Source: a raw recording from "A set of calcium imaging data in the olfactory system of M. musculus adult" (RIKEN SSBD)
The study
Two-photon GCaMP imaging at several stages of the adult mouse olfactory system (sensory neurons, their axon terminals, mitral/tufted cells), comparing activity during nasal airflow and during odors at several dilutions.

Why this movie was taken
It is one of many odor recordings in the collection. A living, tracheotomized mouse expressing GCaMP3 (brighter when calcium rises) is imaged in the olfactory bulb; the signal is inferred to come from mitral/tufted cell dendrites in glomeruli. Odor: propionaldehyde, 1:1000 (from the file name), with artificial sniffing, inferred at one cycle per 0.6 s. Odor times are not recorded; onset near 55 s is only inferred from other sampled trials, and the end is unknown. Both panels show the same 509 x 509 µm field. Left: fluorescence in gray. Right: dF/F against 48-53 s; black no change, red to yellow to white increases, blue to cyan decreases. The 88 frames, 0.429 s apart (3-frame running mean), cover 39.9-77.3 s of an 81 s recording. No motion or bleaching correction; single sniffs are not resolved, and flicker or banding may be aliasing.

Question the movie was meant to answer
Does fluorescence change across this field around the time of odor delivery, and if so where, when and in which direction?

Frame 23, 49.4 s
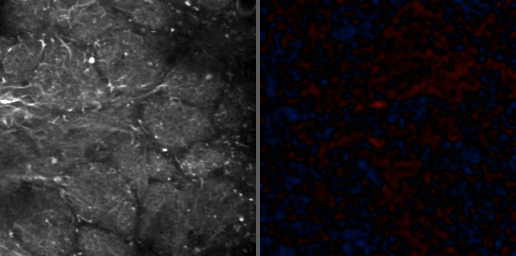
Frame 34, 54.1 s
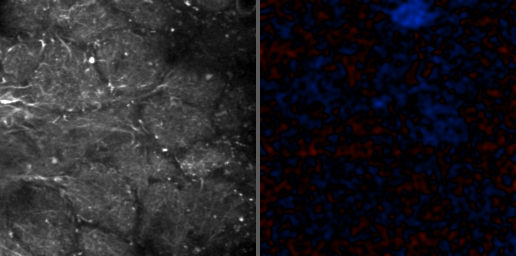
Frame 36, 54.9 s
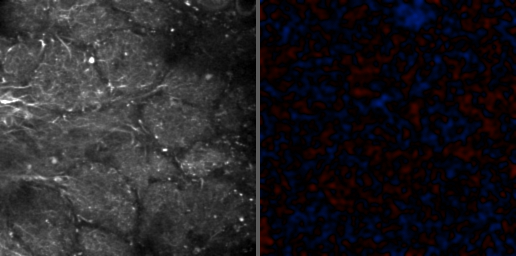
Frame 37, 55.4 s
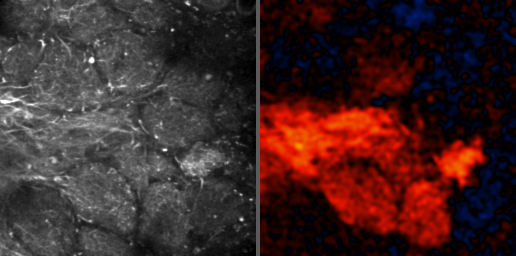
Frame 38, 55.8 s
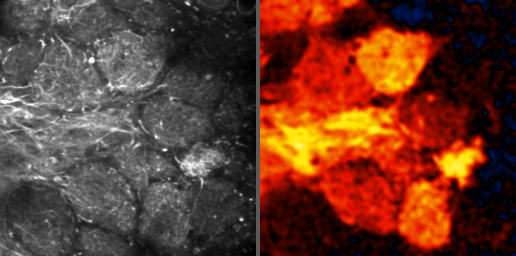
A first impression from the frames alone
One small neuronal process has its own calcium history before, during and long after the odor. Frames: a spot at the same relative place in the close-ups rises briefly at 49.4 s (about +13%). It is low from 53.7 to 54.9 s (about -11%), when the dip runs as a tail toward the middle hot spot. It stands out from the surrounding neuropil only by about 61 s, holds through the 67-68 s collapse, re-brightens near 75-76 s and is still raised at 77.3 s. The earlier notes treated the pre-odor streak, the pre-odor dip and the late spot separately. Their shared position suggests one process. Inference: it may be the dendrite of a single tufted or juxtaglomerular cell with slow calcium, plateau-like firing or input from outside the field. The dip's shape also suggests the upper and middle spots are physically connected, so their later difference could be compartmental calcium within one cell rather than two cells.

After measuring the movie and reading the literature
A small neuron piece ramps slowly, outlasts odor
In three recordings of one field in a mouse's olfactory bulb, a spot about 20 micrometres long flickered irregularly before odor, took one to three seconds longer than the tissue around it to reach half its odor response, and stayed bright after that tissue had dimmed; before odor it flickered in step with a spot about 75 micrometres away, and not consistently with the nearby bright fibre it seemed to belong to.

What cannot be tested comes first: there is no depth stack, sparse label, blank trial or other odor, so that this is a single cell, and why it behaves so, remain inferences. The sample is one spot in one field, in three trials.

The first reader proposed that an early bump, a pre-odor dip and a late bright spot belong to one process. They share one place: all three peak at the same pixel, and the bump is the strongest local rise in the field at that moment. Registration does not remove it. The dip cannot be separated from slow drift, and its tail toward the middle hot spot is noise.

The two sister trials show what is characteristic. In 3 of 3 the spot flickers before odor about twice or more as strongly as equally bright tissue, at different moments each time, although after strict regression one trial sits only at the 99th percentile. In 3 of 3 it climbs slowly. It starts within a second of its surround but reaches half-height 1.6 to 2.5 s after the mid-left neuropil. It holds through the collapse near 68 s and is still 24 to 56% up at 77 s. The slow climb explains why it stands out only near 61 s. The 76 s re-brightening occurs in 1 of 3 trials.

The suggested link to the lower fibre spots is not supported: pooled pre-odor correlations are near zero and both spots rise sooner, though weak coupling to the lower streak in two trials is not excluded. The spot instead follows a small curved structure about 75 um away. Chosen from two trials and tested in the third, the link holds at r 0.52 to 0.68 and survives the other panel and non-overlapping frames, but 5 of 250 random seeds did as well. One cell crossing the plane twice is slightly favoured over two cells of one glomerular module.

None of this is new in kind. Juxtaglomerular cells fire spontaneously (PMC3578271) and share pre-stimulus fluctuations within a glomerulus (PMC6397951). The nearest paper, PMC4219419, reports slow-rise, slow-decay responses of mitral cells and interneurons to 15 s odors, with tufted cells adapting. Nor is it unique in this field: the twin glomeruli and fibre spots persist too, and parts of the twin glomeruli are both slow and persistent. The source paper could not be read.

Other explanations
1. U and P are different cells of one glomerular module: about 40%. PMC6397951 reports more correlated pre-stimulus fluctuations within a glomerulus. No glomerulus-sized area follows U in the seed map.
2. U, M and L are one process with compartmental calcium (reader's idea): about 12%. Against: pooled, filtered pre-odor r with M -0.09, L -0.10 (null 95% 0.36); tail is noise; M and L half-rise 0.9-2.0 s before U. For: unfiltered r with M is 0.33 in trial 9 (-0.17, -0.18 in the others) and with L 0.06/0.33/0.30, so weak coupling to L is not excluded. Decay constants 12.5/6.6/8.8 s for U, 4.9-6.9 for M and L, nearly overlapping in trial 9. M and L are weakly linked late (0.48; null 95/99% 0.41/0.51).
3. Motion or focus: about 5%. In-plane shift SD at most 0.11 px, frame similarity r 0.01-0.19 with U. Against: a bright spot beside U correlates 0.43/-0.12/0.32 with it, regression lowers U's SD to 3.3% in trial 7 with one model, and axial motion is unmeasured.
4. Noise or selection: under 3% for the late signal (3 of 3); about 10% for flicker and partner, and more for any single small bump.
5. Sniff aliasing: 0.6 s cycles at 2.33 Hz give about 1.5 s (calculation), unlike the irregular bumps. Aliased heartbeat is not excluded.
Percentages are not exclusive: 1 and 2 concern different links.

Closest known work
NEAREST: PMC4219419 (opened, passages): tufted, mitral and glomerular-layer interneurons under 15 s odors; slow-rise, slow-decay and persistently growing responses in mitral cells and interneurons, tufted cells mostly adapting. Same: slow climb under long odor. Left as new: one spot that also flickers before odor with a distant partner, and outlasts its local neuropil, in three trials of one field.
PMC6397951 (opened, passages): juxtaglomerular cells with occasional pre-stimulus transients, more correlated within a glomerulus; slow-rising and persistent glomeruli. Same: spontaneous events, shared fluctuations, late signal. Differs: GCaMP6f somata, short odors, no U/P pair.
PMC3578271 (opened, passages): about 90% of odor-responsive juxtaglomerular neurons fire without odor. Differs: dye loading, 2 s pulses.
PMC6597857 (opened, passages): artificial inhalation; prolonged excitation in some mitral/tufted cells, often longer than the 4 s between sniffs. Differs: single inhalations.
PMC3166066, PMC12044044 (not opened, abstracts only): spontaneous bulb activity; long-lasting excitation involving CCK tufted cells.

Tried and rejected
Rhythmic firing: lag-window autocorrelation significant in 1 of 3 trials (p about 0.001; others 0.83, 0.91); rejected as general.
Trial-locked pre-odor events: cross-trial r near zero.
Dip tail as a connection: noise.
Late raw correlations among U, M, L and twin glomeruli (0.75-0.98): all fall together, so uninformative.
Persistence unique to U: rejected. 5 clusters stay above 40% near 70-73 s in 3 of 3 trials: U, M, L, the twin-glomeruli area and a lower-left spot.
Slow rise unique to U: rejected as stated. Top-edge regions and, in trial 7, a lower-left glomerulus are also slow; U was not among the 5 largest slow clusters in trial 7, and 4.6% of responding pixels there are as late. Slow AND persistent in 3 of 3 gives 4 clusters: U and 3 on the right edge of the twin glomeruli.
Lag of P versus U: 0 or -1 frame, unresolvable.
Production by processing: the 3-frame mean acts on every pixel alike, every-third-frame samples keep the U-P link, and the right panel agrees, though it derives from the same recording. The 48-53 s baseline contains the bump and makes the dip look deeper. Compression and the unsubtracted offset make absolute percentages approximate.

